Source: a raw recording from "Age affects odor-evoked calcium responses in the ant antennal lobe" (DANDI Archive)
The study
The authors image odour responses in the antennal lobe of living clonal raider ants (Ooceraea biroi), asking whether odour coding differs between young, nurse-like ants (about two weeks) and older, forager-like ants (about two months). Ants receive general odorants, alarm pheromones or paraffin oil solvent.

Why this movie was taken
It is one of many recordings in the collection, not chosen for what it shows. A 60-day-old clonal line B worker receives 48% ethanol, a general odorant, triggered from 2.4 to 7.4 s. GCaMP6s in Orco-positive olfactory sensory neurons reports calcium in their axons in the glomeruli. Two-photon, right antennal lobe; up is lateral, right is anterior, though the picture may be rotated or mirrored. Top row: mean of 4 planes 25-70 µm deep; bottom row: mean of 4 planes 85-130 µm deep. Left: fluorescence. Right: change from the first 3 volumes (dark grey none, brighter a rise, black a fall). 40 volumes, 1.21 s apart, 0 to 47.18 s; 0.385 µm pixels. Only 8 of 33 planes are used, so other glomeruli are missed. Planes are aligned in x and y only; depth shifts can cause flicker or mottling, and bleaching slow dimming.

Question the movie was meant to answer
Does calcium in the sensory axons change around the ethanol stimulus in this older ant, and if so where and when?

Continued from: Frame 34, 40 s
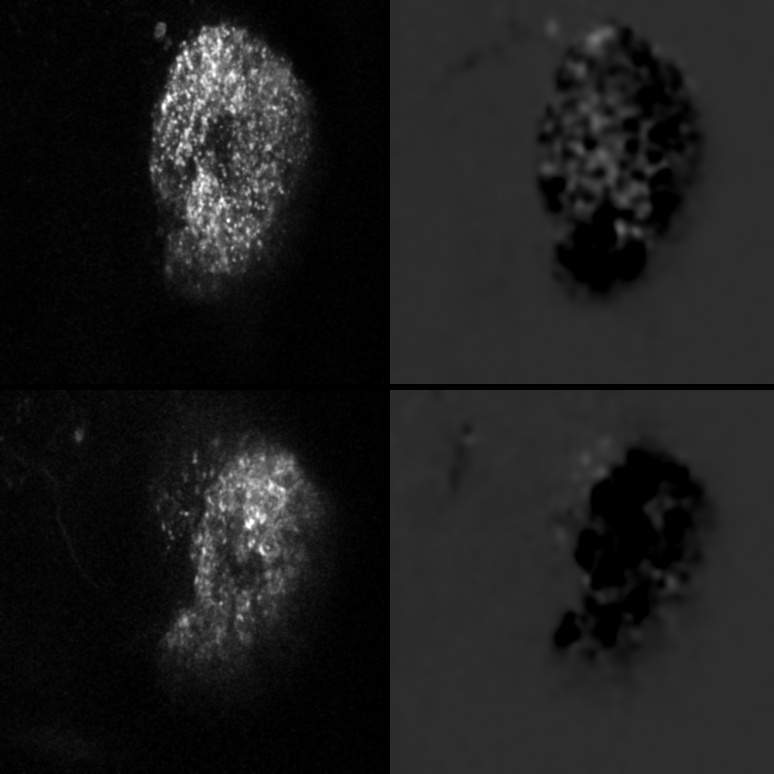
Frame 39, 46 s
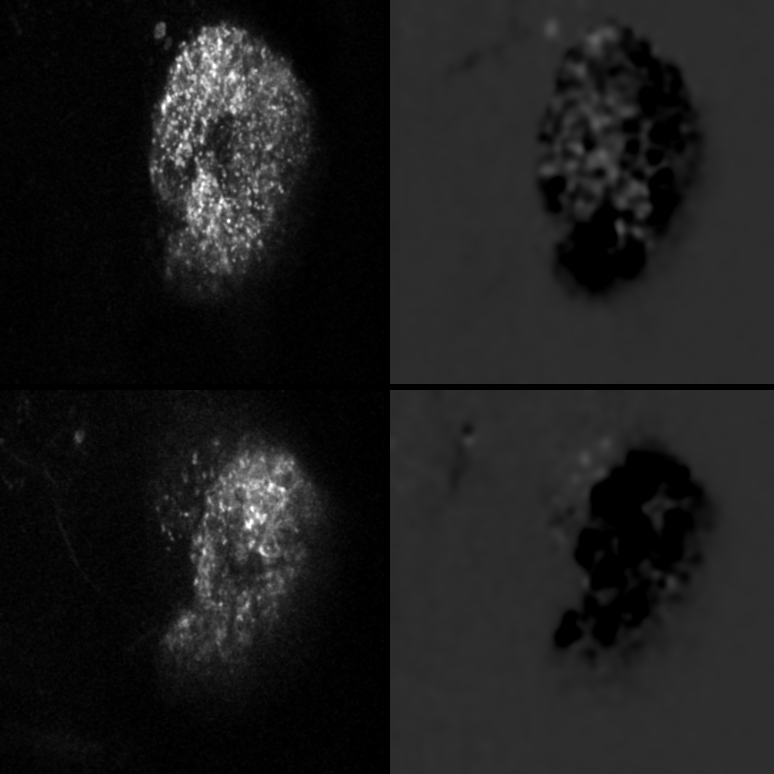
The lobe is still rocking, now mostly in its displaced position, and its sensory axons end the recording without a new glomerulus-filling calcium rise, almost 39 s after ethanol ends. The shallow mosaic holds from 40 to 42 s, relaxes at 44-45 s about as fully as it did at 39 s, and returns at 46 s with the same spots, including the small rise beside the dark medial end. The axon puncta posterior to the deep neuropil fade and return with it, again as expected of fixed terminals being re-sliced rather than changing activity.

The shallow medial end and the deep anterior-lateral neuropil stay dim throughout, so a lasting depth offset, probably with bleaching, underlies the rocking.

Across the recording, the best candidate for ethanol excitation is the small lateral glomerulus-like patch that rose from 5 s and faded by about 20 s. It is weak, and movement blurs its size and duration. Movement could hide other weak responses, and most planes are unsampled. Inhibition stays unresolved, since the losses began before the odour, deepened long after it and never recovered in step with its offset.

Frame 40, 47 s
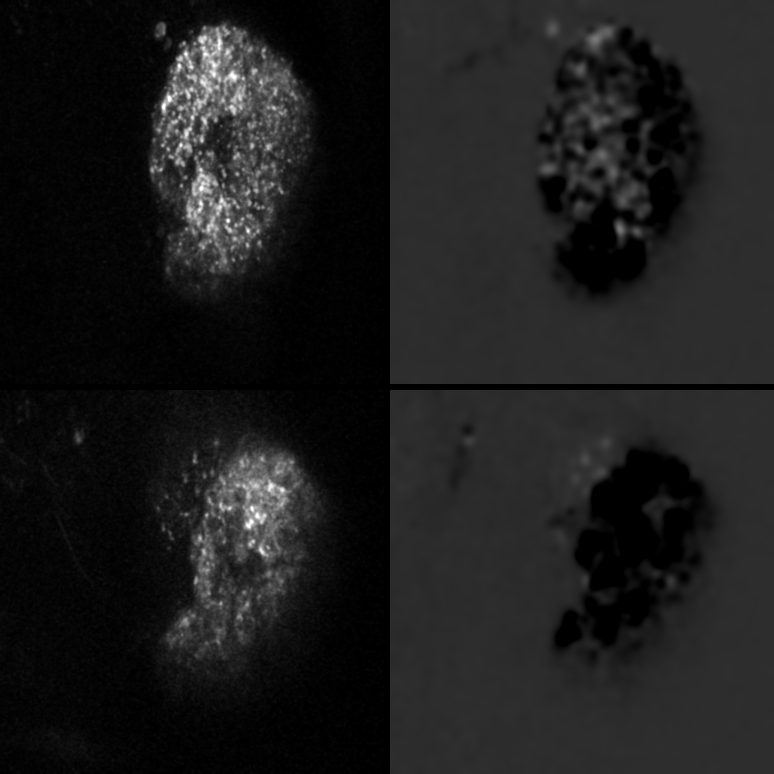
The lobe moves slightly further into its displaced position in this last volume (46 s was the second-to-last), and its sensory axons show no new calcium rise filling a glomerulus, nearly 40 s after ethanol ends. The shallow mosaic keeps the same spots, with sharper contrast, including the small paired rise beside the solidly dim medial end. At depth, the anterior-lateral loss is unchanged and the axon puncta posterior to the neuropil stay visible, while the medial-posterior clump eases from about 27% to 18% below its starting level.

A spot pattern this stable from one volume to the next means the tissue moved little over this second. It fits fixed terminals cut at an offset depth, probably with some bleaching. The clump's easing comes with the extra displacement, so its dimming probably depends on depth. Steady suppression of resting calcium could also hold still, so stability alone does not rule it out, but no recovery here ties the losses to the odour. The conclusion stands: a weak, probable ethanol-evoked rise in one lateral glomerulus early on, and inhibition unresolved.

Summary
Orco-positive sensory neurons carry odour signals from the antenna to glomeruli, where spikes open calcium channels in their terminals and GCaMP6s brightens. At 0 s these terminals already glow, from indicator level and resting calcium together. After the ethanol trigger (2.4-7.4 s), one small glomerulus-like patch in the shallow lobe, lateral to the dark core, brightens from 5 s. It stays about 6-8% above its starting level to 8 s while the lobe around it dims, is still raised at 12-17 s, and returns to its starting level by about 21 s. Signal elsewhere mostly falls: the deep neuropil declines steadily from 0 s, before the odour, and drops abruptly at 7 s with a visible jolt. The lobe shifts again around 10 s, mostly relaxes at 12 s, and shifts around 21 and 30 s. From 30 s it rocks between two positions, repeating nearly the same mosaic, and ends displaced at 47 s. Puncta outside the deep neuropil tend to brighten with the displaced position, as expected if fixed tissue is being re-sliced. Beneath this, the lobe grows dimmer, by 47 s about 16% in the shallow planes and a third at depth, probably from slow depth drift and bleaching, although a fall in resting calcium is possible.

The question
Probably yes, weakly, in one place. The lateral patch starts to rise about 2.4 s after the trigger, is up to about 12 µm across, and remains when volumes with matching speckle are compared, so movement alone explains it poorly. The same place brightens by 20-35% at the same time in another ethanol recording from this ant, and a similarly placed glomerulus responds in one other older ant. My confidence is moderate, because jolts at 7-10 s blur the size and duration. Isopropanol also brightened this region in this ant, during movement, so the patch need not be specific to ethanol. I see no other convincing rise. The losses began before the odour and do not recover in step with its offset, so drift explains them better than inhibition, but suppression remains possible. In all, 25 of 33 planes are not shown. Without a solvent control, this trial cannot separate ethanol from the air pulse or show that age matters.

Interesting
1. The lobe moves repeatedly between two positions, most clearly from 30 to 47 s. Muscle contraction or haemolymph pumping could drive this. I am confident of the movement but not its cause. Fast single-plane imaging with video of the body and antennae would test it.

2. The first large jolt comes at 7 s, about 5 s after the trigger and as the odour ends. Ethanol may have provoked a movement, but similar shifts recur long after odour, so confidence is low. Repeated ethanol, solvent and no-stimulus trials, with recorded behaviour, would show whether movement locks to odour.

3. Signal declines unevenly, most in the deep neuropil and shallow medial end, where almost half is lost. I am confident of the pattern; depth tilt plus bleaching is likely, while regional suppression of resting calcium is possible. A calcium-insensitive reference fluorophore with three-dimensional registration would separate these and would also give the true size of the lateral response; blocking GABA receptors would then test presynaptic inhibition.

